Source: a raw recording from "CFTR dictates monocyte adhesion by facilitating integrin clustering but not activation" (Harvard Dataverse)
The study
The authors ask how CFTR, the channel mutated in cystic fibrosis, affects monocyte adhesion and the integrins involved. The archive holds flow-chamber recordings from three experiment days, with or without the chemokine CCL2 and with 0, 10 or 50 uM CFTR inhibitor.

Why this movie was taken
It is one recording of many, made so that monocyte behaviour under flow could be compared between conditions. This one has CCL2 and no inhibitor; no addition during the movie is recorded. 'Rolling' names the assay, not what each cell does. The sheets label the run '5P10I10CCL2'; the paper describes a chamber coated with P-selectin and ICAM-1. The monocytes' source is not recorded for this assay (human blood monocytes elsewhere in the study). Single greyscale panel, transmitted light with DIC-like relief; nothing is fluorescent and integrins are not labelled. Dark bands at top or bottom appear to be chamber walls. Flow is right to left (inferred); shear stress and time since perfusion began are unknown. 512 x 512 px, about 0.97 um per pixel (inferred). 200 frames, 0.3 s apart, 0 to 59.7 s: every third raw frame, fixed contrast, no registration or shading correction. No timestamps.

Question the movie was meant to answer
How do monocytes move or stay in place on the chamber surface under flow with CCL2 and no CFTR inhibitor?

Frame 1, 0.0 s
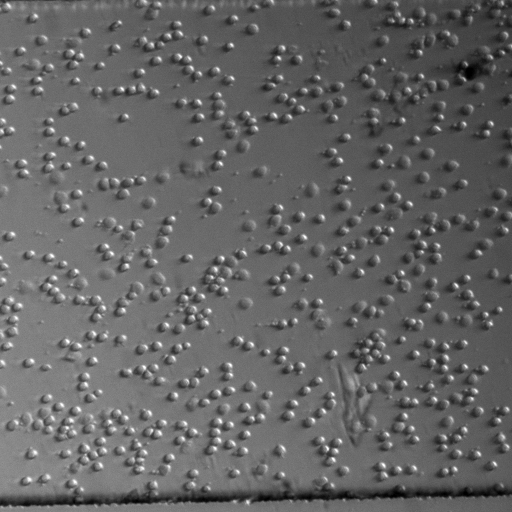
Monocytes have settled on a chamber floor reported to carry P-selectin and ICAM-1, a stripped-down version of an inflamed vessel wall. In other flow work, PSGL-1 on the monocyte's microvilli forms brief catch bonds with P-selectin. These slow the cell and let it roll as bonds break at the rear and form at the front. CCL2 acting on CCR2, a Gi-coupled receptor, then triggers inside-out signalling through Rap1, talin and kindlin. This shifts β2 integrins such as LFA-1 and Mac-1 toward high affinity for ICAM-1, turning rolling into arrest. With CFTR uninhibited, this run asks how firmly CCL2-exposed cells hold.

Several hundred cells already populate the surface, so capture or settling began before recording. Most are compact and round, about 10 µm across, with crisp relief and no obvious broad lamellipodia, so little spreading is evident. Paler, broader, low-relief cells are scattered among them; they may be flattening, dying, or simply lying at another focal depth. Many cells touch in short chains and clusters, perhaps because bound cells catch passing ones or shelter them from flow, though clumping before entry would look similar. One frame cannot separate arrested from slowly rolling cells; displacement over the coming seconds will.

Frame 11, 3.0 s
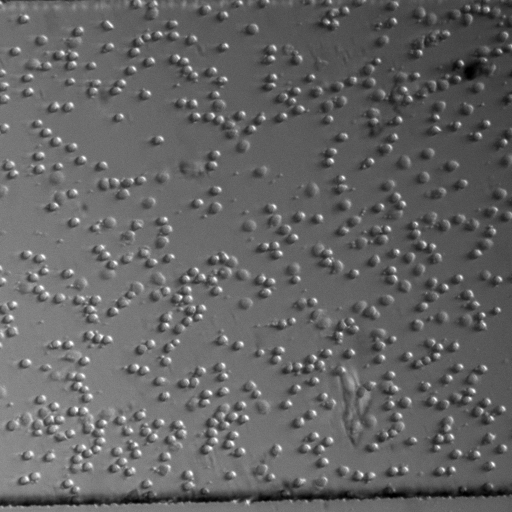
Most compact monocytes are rolling rather than arrested. About 70% of those that can be followed advance by more than 1.5 µm in 3 s, many by about half to one cell diameter (5-10 µm), at roughly 2 µm/s, while staying round. That slow travel fits repeated P-selectin/PSGL-1 bond turnover, though the bonds are not visible here. The shared direction supports the inferred flow. Rolling is not always smooth: one isolated cell in the open area covers nearly 40 µm, but about 26 µm of that is a single slip between 0.9 and 1.2 s, and otherwise it creeps. Probably its last load-bearing bonds failed together before it rebound.

The paler, broad cells barely move. This weakens my suggestion that they merely lie at another focal depth and favours flattened, firmly held cells, probably through ICAM-1-binding integrins, though dead or nonspecifically stuck cells could look similar.

A loose clump of about ten cells sweeps downstream within the first second, breaks up around the elongated object on the floor, and leaves a string of cells just beyond it that then slows. Weak cell-cell contacts probably gave way as individual cells regained surface bonds. Arrest under CCL2 is therefore only partial so far.

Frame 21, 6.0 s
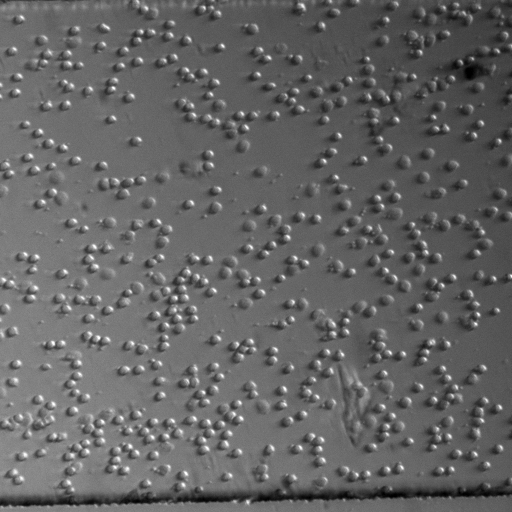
Monocyte adhesion is now clearly split: many compact cells keep rolling, but some hold in place, so a round shape does not mean a cell is unarrested. In the open area, a row of four round cells and the single cell just above it have not moved since 0.0 s, nor have the pale flat cells near them. Firm arrest before spreading would fit ICAM-1-bound β2 integrins, though unusually durable selectin bonds could look the same over so short a time. The isolated cell that slipped earlier covers about 22 µm, again unevenly: it creeps at a few µm/s, then slips roughly 13 µm around 4.8-5.4 s. Since no neighbour touches it, sudden bond failure and recapture can belong to a single cell.

The string beyond the elongated object held only briefly. Around 4 s most of it appears to let go, bunches into a rosette against a slowly rolling pair, pauses, then slips past as about five cells while the pair stays behind. Contact with neighbours probably braked it. Nearby, the dense cluster tightens as arriving cells catch on it; this supports bound cells trapping passers-by, but crowding then confounds substrate adhesion.

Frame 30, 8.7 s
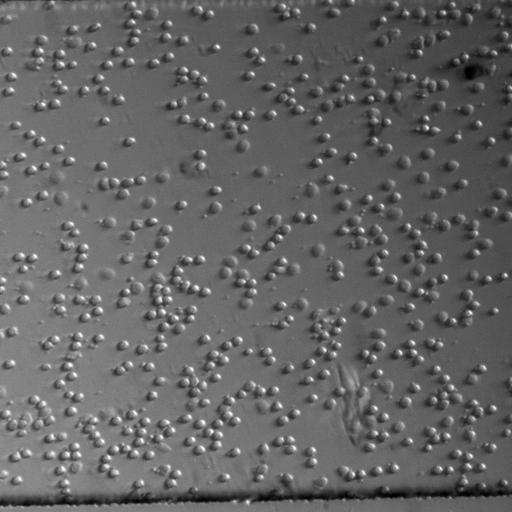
Rolling and arrest now coexist between near neighbours. The row of four round cells and the one just above it have held for nearly 9 s, which makes chance pauses between selectin bonds less likely and strengthens the case for integrin-mediated arrest. A few diameters away, lone round cells roll on by about 6-8 µm in 2.7 s, still 2-3 µm/s. Flow should be similar there, so the difference probably lies in each cell's bonds or its response to CCL2.

The dense cluster, having tightened, now partly gives way. Its lower cells barely move, but around 7.2-7.8 s a knot of upper cells slips roughly 10 µm downstream, much faster than the usual roll, then stops beside a pale flat cell. This suggests a few firmly attached cells anchor the cluster while others are held only by weak surface bonds or contact. The pale cell probably acts as the next obstacle, so stopping there need not mean integrin activation.

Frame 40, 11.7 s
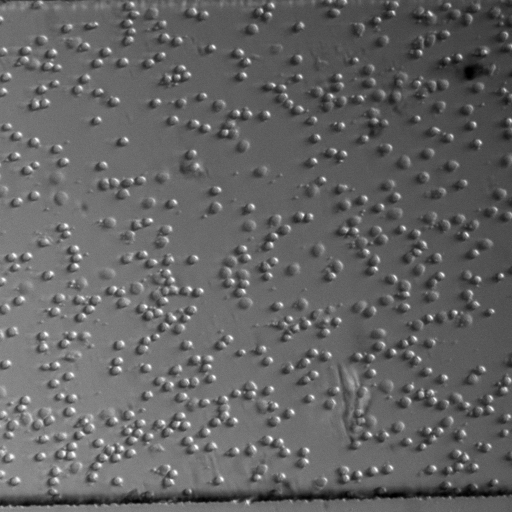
Monocyte adhesion keeps its two-state pattern. The row of four and the cell just above it have now held for nearly 12 s, while nearby lone cells still cover 6-9 µm in 3 s. No obvious new wave of arrest appears, so CCL2 has not pushed this population into wholesale sticking, at least on this timescale.

Crowded cells mainly change by trading contacts. A clump lodged against two pale cells just downstream of the elongated object lets go around 9.3-9.6 s. It slips roughly 10 µm in 0.3 s, then slows to several µm/s as it strings out behind a slowly moving pair. The pale cells stay put, so they were temporary obstacles. The slowing may reflect contact with the pair, new selectin bonds, or both.

Elsewhere a compact rosette opens into a loose row, as its members advance by unequal distances. This suggests that cell-cell contacts are weak and each cell's surface bonds set its pace.

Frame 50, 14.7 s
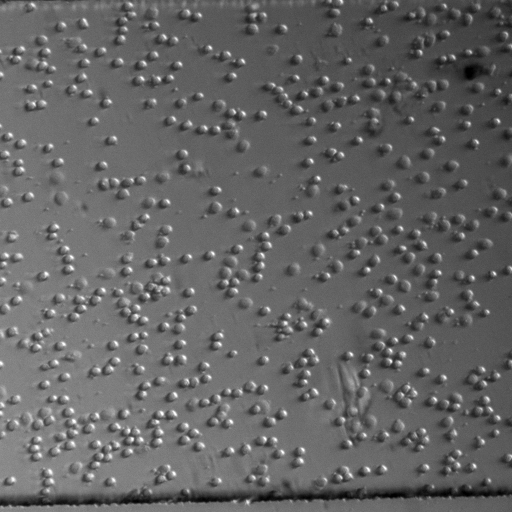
Monocyte adhesion here looks less like a one-way progression to arrest and more like repeated capture, release and recapture. Around 12.3 s one cell slips from a loose group, blurs as it covers a few tens of µm within a second, reaches a lone cell, then slows at a touching pair. By 13.8 s the three form a slow string. Probably its remaining selectin bonds failed together, and contact with the slow cells let it rebind, though blockage or shelter from flow could brake it too.

The dense cluster splits again: some upper cells pack into a compact rosette, while lower ones slip downstream and regroup. Nearby cells trail at about 3-4 µm/s.

The row of four and the single cell above it have now held for nearly 15 s, whereas open-area rollers cover about 3-11 µm in 3 s. That persistence further favours integrin-mediated arrest, in a minority that is not visibly growing.

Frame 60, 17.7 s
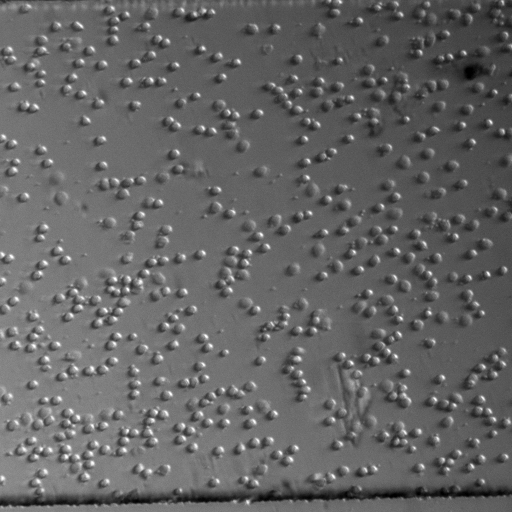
Clumped monocytes are now mostly limited by how long the group stays lodged. The rosette in the dense cluster works loose from the pale cell beneath it from about 15.3 s and strings out. By 17.1-17.7 s it has repacked beside the next pale cell, roughly 30 µm downstream, while many lone rollers cover only about 4-10 µm. A clump that stands taller in the flow should feel more drag on its few attached cells, which could explain bursts faster than single-cell rolling, though individual identities blur inside it. The pale cell it left has not moved.

Similar catching occurs elsewhere: a slow string of cells advances about 10 µm into a group of pale cells and bunches there, and a rolling pair draws level with a slower cell to form a three-cell column across the flow.

The row of four and the cell just above it have held for nearly 18 s with no obvious spreading, so stable arrest evidently does not require visible flattening on this timescale. No comparable new arrested group appears.

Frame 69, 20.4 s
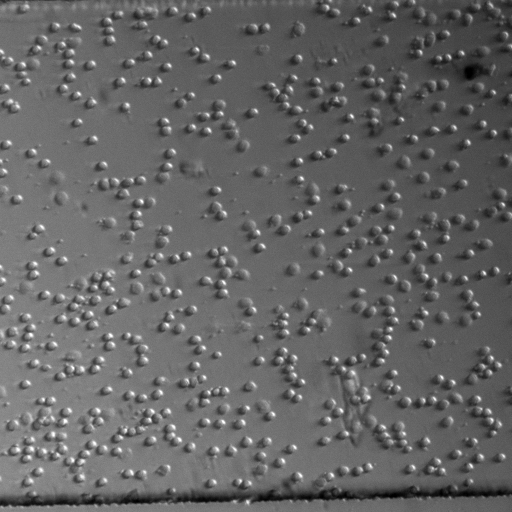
The monocytes keep their mix of rolling, brief capture and stable arrest, and contact with neighbours can both form and fail within seconds. A three-cell column across the flow breaks as its middle cell slips ahead by about 27 µm, while the outer two advance only about 4-8 µm, near the usual rolling pace. Those two probably kept more surface bonds, with little cohesion to hold the third. Nearby, a faster single cell catches a slow pair around 19.2 s, and the three stay together in a new column through 20.4 s.

The dense cluster's rosette strings out past its pale obstacle and repacks roughly 20 µm downstream beside another, repeating the lodge-and-release cycle.

The row of four and the cell just above it have now held for about 20 s. Pale cells are less uniform: most stay put, but a rough-textured one near the upper wall travels about 20 µm, so paleness alone does not indicate integrin-mediated adhesion.

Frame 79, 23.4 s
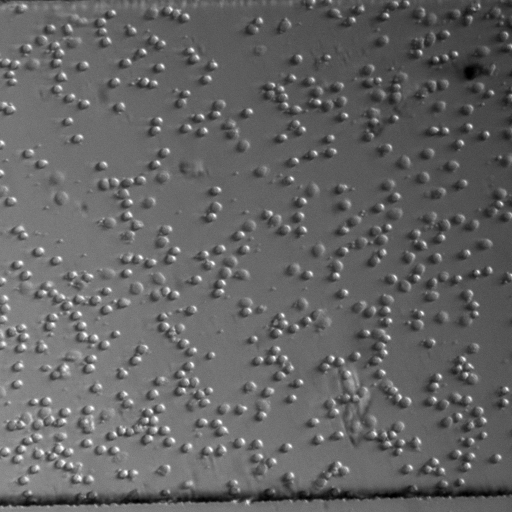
Arrest varies across the surface and is not confined to the row of four. The row and the cell just above it have now held for about 23 s, but scattered compact cells in the upstream half also stay put over these 3 s, among many motionless pale cells. About half of the tracked cells upstream move less than 1.5 µm in 3 s, against about a third downstream, where lone rollers still cover about 3-17 µm. Uneven ligand coating or longer residence upstream could explain this, but neither is measured here.

Below that half-arrested region, loosely held monocytes keep collecting on slower ones. Just downstream of the dense cluster's lower cells, two cells advance about 10 µm in 0.6 s, stop against a slowly rolling pair, and by 22.5-23.4 s the group is part of a winding chain. The cluster's upper rosette slips roughly 20 µm by 22.5 s, then partly strings out. Neighbours probably brake these cells mechanically or let them rebind P-selectin, so chain formation need not mean CCL2-driven integrin activation.

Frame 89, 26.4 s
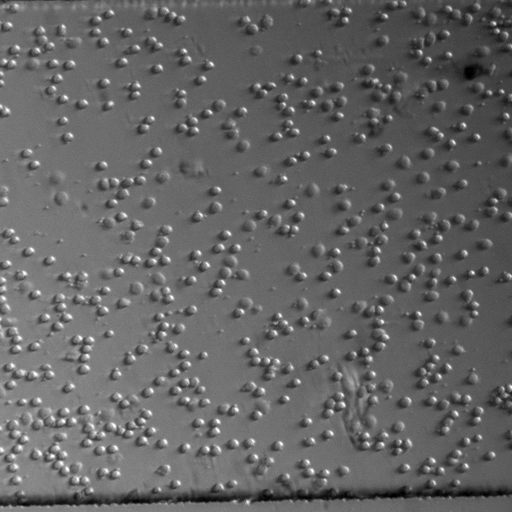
The strongest evidence that arrest belongs to individual monocytes now comes from right beside the held row. The row of four and the cell just above it have stayed put for about 26 s, yet a cell one or two diameters below slips about 14 µm in 3 s, and the next one down about 5 µm. Such close neighbours should share similar coating and flow, so differing bond number or integrin activation is the likelier explanation, although very local ligand patches remain possible. Nearby lone rollers cover roughly 2-8 µm.

Clumped cells still cycle. In the dense cluster, the upper rosette unravels into a curved string by about 25.5 s. A separate small clump packs into a rosette, then opens after 25.8 s as its leading cells advance 10-15 µm in 0.6 s toward a slower cell. The winding chain's rear cell catches a slow pair, forming a column.

New cells also gather into a rosette at the upstream edge, so the supply of monocytes has not stopped.

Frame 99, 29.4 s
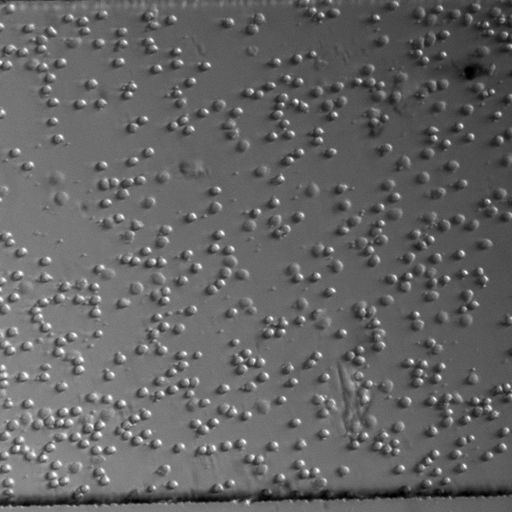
Loosely bound monocytes continue to move by stick-slip, while the arrested minority neither grows nor lets go. Just above the dense cluster, a knot of three cells creeps along until about 28.5 s. Its leading cells then jump roughly 10 µm in 0.3 s, and the trio slows as an open line. So sudden a release would fit load sharing: once a few selectin bonds break, the rest carry more force and fail together, until new bonds form downstream. Loss of shelter behind a neighbour could also start it.

Packing runs the other way too. A ragged string downstream of the elongated object gathers into a rosette of about five, and the upstream-edge rosette moves roughly 20 µm inward and loosens, with more cells behind it.

The row of four and the cell above it have held for about 29 s. A round cell tucked beneath them has held just as long, while the next one down rolls about 5 µm, so the contrast between close neighbours persists. Lone rollers mostly cover 5-16 µm.

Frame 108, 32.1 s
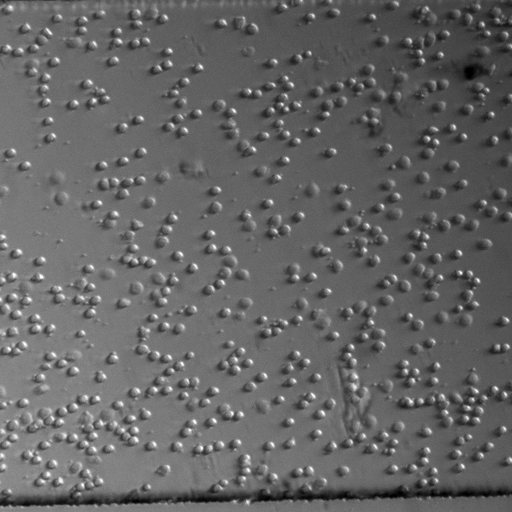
The monocytes keep cycling between release and catching, and cells that let go can travel far faster than they roll. Upstream of the elongated object, a compact cell holds position throughout. At 31.8 s the floor just upstream of it is empty; by 32.1 s a blurred string of about three cells fills that gap and overlaps the held cell, so its members covered some tens of µm within 0.3 s. Most of their load-bearing surface bonds had probably failed. The held cell may brake them by obstruction or shelter, but one frame cannot show whether they stop there or are still passing, so this is not yet capture.

A small knot in the downstream half also runs about 30 µm, mostly between 30.6 and 31.5 s, and bunches with slow rollers. Cells reaching the elongated object line up along it across the flow, so retention there need not reflect ICAM-1 binding.

The row of four, the cell above it and the cell tucked beneath have held for about 32 s. The next cell down rolls about 10 µm. Stable arrest therefore remains cell-specific, with no clear recruitment to it despite CCL2.

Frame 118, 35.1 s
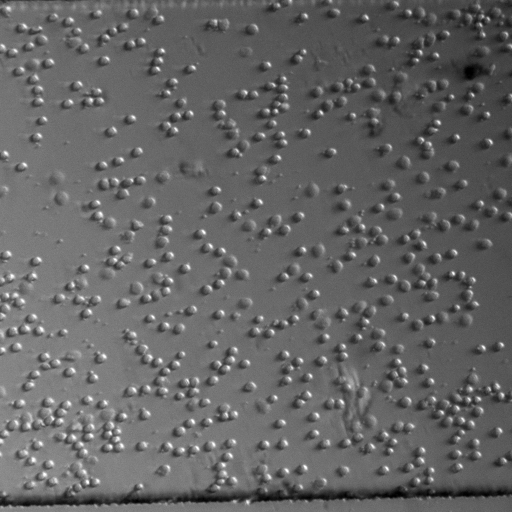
Monocyte adhesion stays two-state, and loosely held cells can lose the surface almost completely. The string that reached the arrested cell upstream of the elongated object is not caught: by 32.4 s that cell is alone again, and a similar string lies just beyond the object, roughly 100 µm downstream. By 33.0 s nearly all of it has left, with about one extra cell remaining. If it is the same string, as timing and lane suggest, it was carried almost freely, so touching an arrested cell had not anchored it.

In the dense cluster, a slanted string beside a pale cell partly slips around 34.2 s, one member blurring, and by 35.1 s about seven cells are packed into a compact block across the flow. Slower leading cells probably braked those behind, so packing need not mean integrin activation. Elsewhere a small mid-field rosette opens into a curved string, and several cells lined up along the elongated object move off downstream, supporting mechanical delay there.

The row of four, the cell above and the cell tucked beneath have held for about 35 s. Just below, a round cell slips about 14 µm past a pale cell that stays put, while lone rollers cover roughly 3-13 µm.

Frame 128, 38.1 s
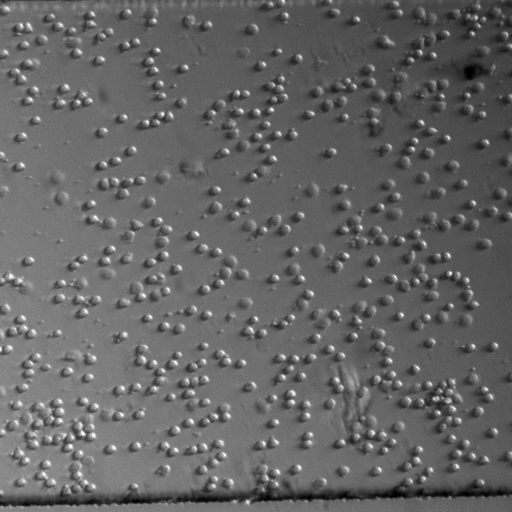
Monocyte clumps near the upstream edge again lodge, release and repack, and here most of one cycle is visible. A loose group packs beneath a pale cell by about 36.6 s and then begins to give way, blurring at 37.2 s. By 38.1 s it has formed a compact rosette roughly 25 µm downstream, leaving the pale cell in place. Drag on the packed group probably overloaded a few selectin bonds until slower cells below braked it. In the upper downstream half, part of a column lets go around 36.0 s and strings out into a row, while one member barely moves, so release follows each cell's own bonds.

The row of four, the cell above and the cell tucked beneath still hold, now for about 38 s. Several compact cells standing alone in the mid-field and near the lower wall also stay put for these 3 s, while lone rollers cover about 2-15 µm. With no touching neighbour to block them, their hold favours true surface adhesion, probably through integrins, though nonspecific sticking remains possible.

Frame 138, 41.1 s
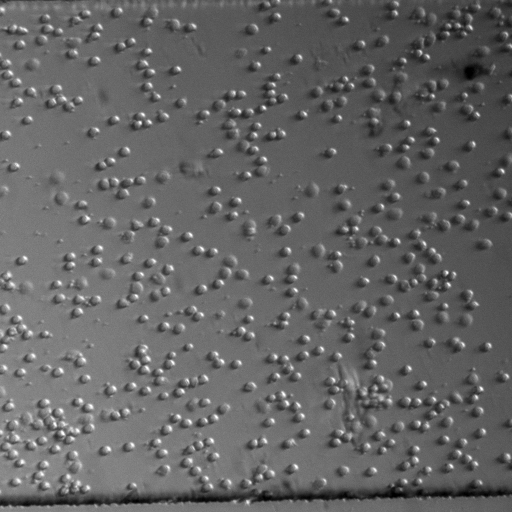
A rosette of monocytes upstream of the elongated object breaks apart, showing how far adhesion differs between cells in one clump. By 38.7-39.0 s it stretches across the flow. Its upper part then jumps about 25 µm by 39.6 s, nearly pauses against slower cells, and jumps another 30 µm or so after 40.5 s, reaching the object as a compact block of about ten. Lower members trail behind as a string, probably because they kept more surface bonds. The pause suggests slow neighbours briefly shared the drag on the block before their hold, or that of its own bonds, failed. Whether the block lodges is not yet clear.

Smaller groups repack too: the leading part of a curved string upstream gathers into a knot while two rear cells stay put, and a short row in the upper downstream half becomes a rosette.

The row of four, the cell above and the cell tucked beneath still hold, now for about 41 s, while nearby rollers cover 4-8 µm. Stable arrest persists without visible spread to these rolling neighbours.

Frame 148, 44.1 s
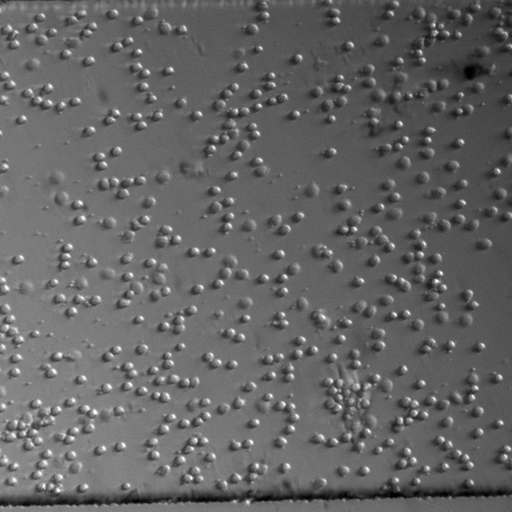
The block of monocytes that reached the elongated object has lodged there. By 41.7 s it has run a further 20-30 µm and opened into a loose patch of ten or more cells behind a few slow ones already at the downstream edge. It then hardly advances through 44.1 s. So sudden a halt in a fast group points first to blockage by the object and the cells ahead. P-selectin rebinding may now be adding to the hold, but this retention is weak evidence for CCL2-driven integrin arrest. A pale cell the block had crossed stays behind, unmoved.

Elsewhere release continues: the rosette near the upper wall upstream slips roughly 15 µm and loosens, and a knot in the mid-field slides past two stationary pale cells to form a slanted string.

The row of four, the cell above and the cell tucked beneath have held for about 44 s, even though a roller slips about 10 µm to the upper cell's flank. Most lone rollers cover 5-11 µm, so arrest remains a stable minority state.

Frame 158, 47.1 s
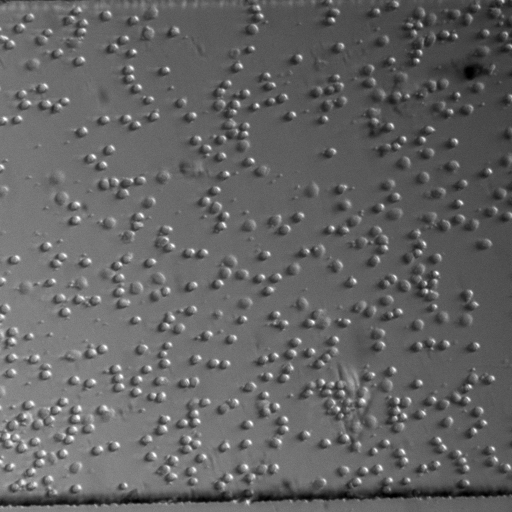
The monocytes behind the elongated object begin leaking free, so their lodgement was temporary. Over 3 s the upper part of the patch strings out into an uneven row, with its leading edge advancing roughly 15-20 µm, while lower cells creep only a few µm. This gradual release, unlike the sudden clump jumps, suggests selectin bonds turning over cell by cell once the slow cells ahead moved on. It supports blockage rather than stable integrin arrest as the main cause of the halt. Just upstream of the object, another loose group packs into a block across the flow.

Single cells show the same independence. In a column of three in the downstream half, the upper cell slips about 20 µm while its partners cover only about 3-8 µm. In mid-field, one cell passes a pale cell by more than 20 µm, yet the compact cell just above stays put.

The row of four, the cell above and the cell tucked beneath still hold, now for about 47 s. Two neighbours above it roll 7-8 µm, so arrest has still not spread to them.

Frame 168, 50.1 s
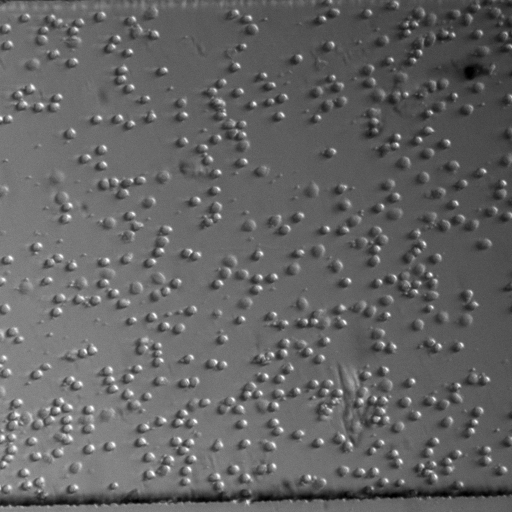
Loosely held monocytes keep replacing one another at the elongated object, so cells there persist partly through turnover rather than stable arrest. The block just upstream lets go around 48.6 s, with some members blurring, and advances roughly 20 µm by 49.2 s. It then barely moves through 50.1 s, crowded onto a pale cell beside the object. That abrupt stop again favours obstruction, perhaps followed by P-selectin rebinding. Downstream of the object, the front of the earlier patch keeps stringing out, while its lower knot stays packed until about 49.5 s and then begins to slip. Cells in one patch thus fail at different times, as expected if each depends on its own bonds and on support from neighbours.

In a mid-field column, two cells stay put while others slip about 9-14 µm. The row of four, the cell above and the cell tucked beneath hold, now for about 50 s. Two isolated compact cells also stay fixed, while several lone rollers cover 8-13 µm, so arrest remains selective.

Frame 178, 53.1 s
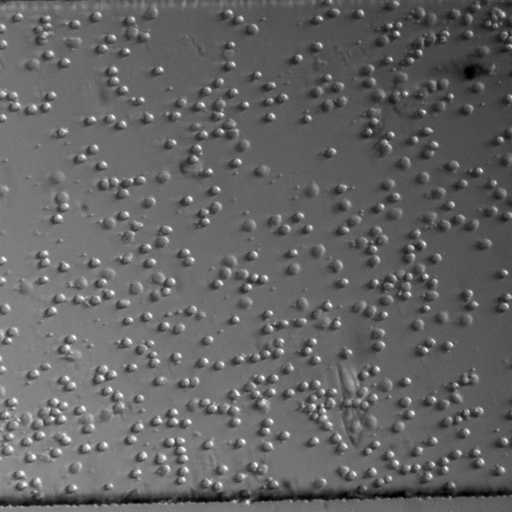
The crowded monocytes at the elongated object break through only in part, so obstruction there wears off cell by cell. From about 50.7 s the block's lower members creep across the object. Between 51.9 and 52.5 s two or three of them slip roughly 20 µm and come to rest against the knot just downstream, trailing from it as a string; that knot is largely the earlier patch. Three or four others still form a row across the object at 53.1 s, and the pale cell has not moved. Failure of each cell's remaining selectin bonds could explain the separate releases, while slow cells ahead provide the new brake.

Further downstream, a knot opens into a slanted line as its leading cells advance. In another group, slow cells queue behind a compact cell that barely moves beside a stationary pale one, so one held cell can delay several neighbours.

The row of four, the cell above and the cell tucked beneath hold, now for about 53 s, as do two isolated compact cells. Lone rollers cover about 4-13 µm. A fresh rosette appears near the upper upstream edge, so monocytes still arrive without a visible growth in stable arrest.

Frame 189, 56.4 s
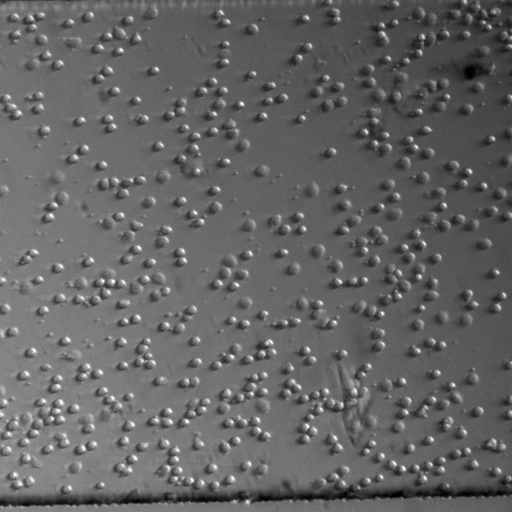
Two monocytes show how completely rolling contact can fail and be regained. They sit in a short row beside pale cells in mid-field until 54.3 s, then vanish, leaving a streak downstream at 54.6 s. By 55.2 s two cells sit about 130 µm further on, among other pale cells, and they have barely moved at 56.4 s. If they are the same pair, as the streak suggests, they were probably carried nearly free by the flow once their last selectin bonds failed. Such an abrupt stop next to pale cells fits obstruction or rapid rebinding better than newly established integrin arrest.

In the upstream half, a few cells at the downstream edge of a mixed group of pale and compact cells also let go, and by 55.8 s form a short row roughly 20 µm ahead. The rosette beyond the elongated object opens into a curved chain, as its members advance unequally.

The row of four, the cell above and the cell tucked beneath hold, now for about 56 s, while lone rollers mostly cover 4-15 µm. Even long jumps by other cells leave this stable minority unchanged.

